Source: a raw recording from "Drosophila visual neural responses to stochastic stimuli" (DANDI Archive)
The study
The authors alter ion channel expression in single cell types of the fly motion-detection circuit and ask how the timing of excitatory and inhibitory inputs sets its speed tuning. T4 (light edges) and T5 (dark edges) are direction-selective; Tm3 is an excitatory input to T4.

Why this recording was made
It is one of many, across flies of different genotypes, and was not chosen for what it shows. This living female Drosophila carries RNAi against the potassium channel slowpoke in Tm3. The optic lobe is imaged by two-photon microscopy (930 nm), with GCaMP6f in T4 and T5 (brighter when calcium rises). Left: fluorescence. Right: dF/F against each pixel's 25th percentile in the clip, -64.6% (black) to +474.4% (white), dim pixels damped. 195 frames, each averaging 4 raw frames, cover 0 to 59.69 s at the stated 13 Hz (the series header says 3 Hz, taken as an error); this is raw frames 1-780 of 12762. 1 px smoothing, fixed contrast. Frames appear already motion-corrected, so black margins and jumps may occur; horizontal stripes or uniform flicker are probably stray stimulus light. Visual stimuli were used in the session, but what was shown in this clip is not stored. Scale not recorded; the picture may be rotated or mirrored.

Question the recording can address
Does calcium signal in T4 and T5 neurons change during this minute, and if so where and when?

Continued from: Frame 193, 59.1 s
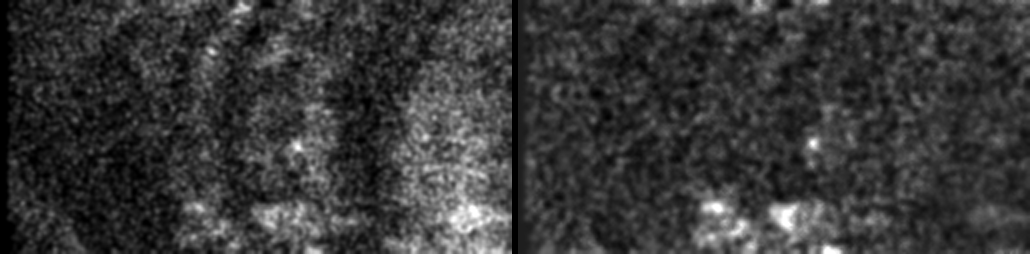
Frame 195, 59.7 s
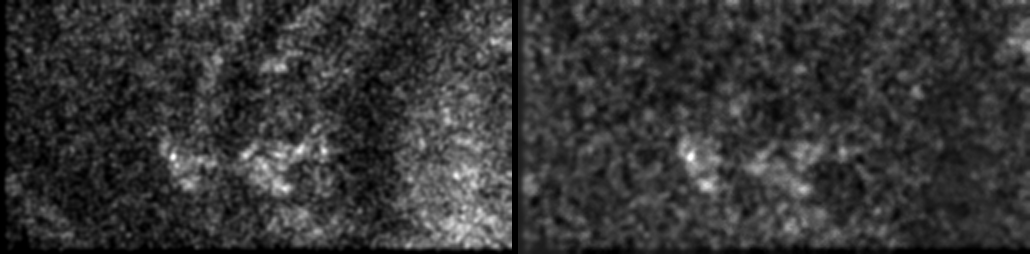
T4 and T5 neurons now carry calcium up the first, outermost band and the third band from the lower edge, so the clusters at 59.1 s were the start of a travelling response. The outermost band leads: its active terminals sit clearly higher by 59.4 s and higher again by 59.7 s. The third band stays active low down at 59.4 s, then lights up at higher sites by 59.7 s as its lower territory dims. The second and fourth bands, which opened this response at 56 s, have meanwhile faded, apart from a remnant beside the gap. The tissue shifts far less than the active sites advance, and the bright patch is only mildly and diffusely raised, so movement or stray light is unlikely to be the main cause.

Direction, layers and order match the wave at 11.4 to 12.3 s, though the calcium rise is weaker here. The opening response in the second and fourth bands also recurs, and the overall pattern matches best at a delay of about 48 s. Stray light is rising in both cases, so a light-edge sequence, probably exciting T4, appears to be repeating. Without a control fly, any effect of Tm3 slowpoke knockdown on timing cannot be judged.

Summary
T4 and T5 neurons turn local light changes into direction-selective signals, and their axon terminals are sorted by preferred direction into four lobula plate layers and retinotopically within each. In this fly four parallel bands, probably those layers, rest near baseline between calcium responses. Numbered from the outermost to the one beside the dark gap, bands 2 and 4 respond from 7.4 s, and a wave then climbs bands 1 and 3 at 11.1 to 12.3 s. A weaker response runs through bands 3 and 1 at 23 to 27 s. Bands 2 and 4 respond again from 31.7 s, followed by a downward wave in band 3 at 33.8 to 35.7 s. Band 3 carries a second downward wave at 46.2 to 47.1 s, joined by band 2, and stays active until about 50.5 s. Bands 2 and 4 return at 56 s and the upward wave in bands 1 and 3 at 59.1 s, so the sequence repeats after about 48 s. A diffuse offset, probably stray display light, rises from 7.4, 31.7 and 55.4 s and falls from about 21 and 45 s; nearly all strong responses occur while it changes. Light edges acting on T4 and dark edges acting on T5 are therefore the probable causes.

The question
Yes, T4/T5 calcium changes, in separate episodes: 7.4 to 12.6 s, 23 to 27 s, 31.7 to 36.6 s with a brief local rise at 38.2 s, 46.2 to 50.8 s, and 55.4 to 59.7 s. The changes are confined to compact sites within particular bands, often shifting along them, with weaker diffuse gains in the bright patch. The long rests coincide with steady light, bright or dim. The same light cycle appears in four other flies of the dataset, and in three of them, two being genetic controls, the largest responses also fall within its ramps, so the stimulus rather than the genotype probably sets the timing. When and where are answered well. T4 and T5 can be separated only by inference from the light, the edges themselves are not recorded, drift may add to the weaker signals, and one fly cannot show a Tm3 slowpoke effect.

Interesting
1. Strong responses pair bands 2 and 4, 1 and 3, or 2 and 3, but not 1 with 2 or 3 with 4. Neighbouring lobula plate layers 1 and 2, and 3 and 4, prefer opposite directions, so each pairing takes one layer from each opponent pair, as oblique motion should. In other flies diagonal gratings activate regions overlapping those of the two component directions [PMC5047565]. I am moderately confident. Test with edges of known direction and layer markers.

2. Band 3 carries an upward wave at 11 s and a downward wave at 34 s, both while the light rises. If its terminals share one preferred direction, this band's axis may map a visual axis roughly at right angles to it. Confidence is moderate. Test by mapping receptive fields along the band and sweeping edges along both axes.

3. Response duration differs: most sites clear within about a second, but one group in band 4 stays raised for over two seconds (56.3 to 58.5 s) and band 3 for about four (46.2 to 50.5 s). Repeated edges, slower clearance or focal drift could explain this. Persistence is fairly certain, its cause is not. Repeat single edges with a calcium-insensitive marker, in this genotype and in controls.

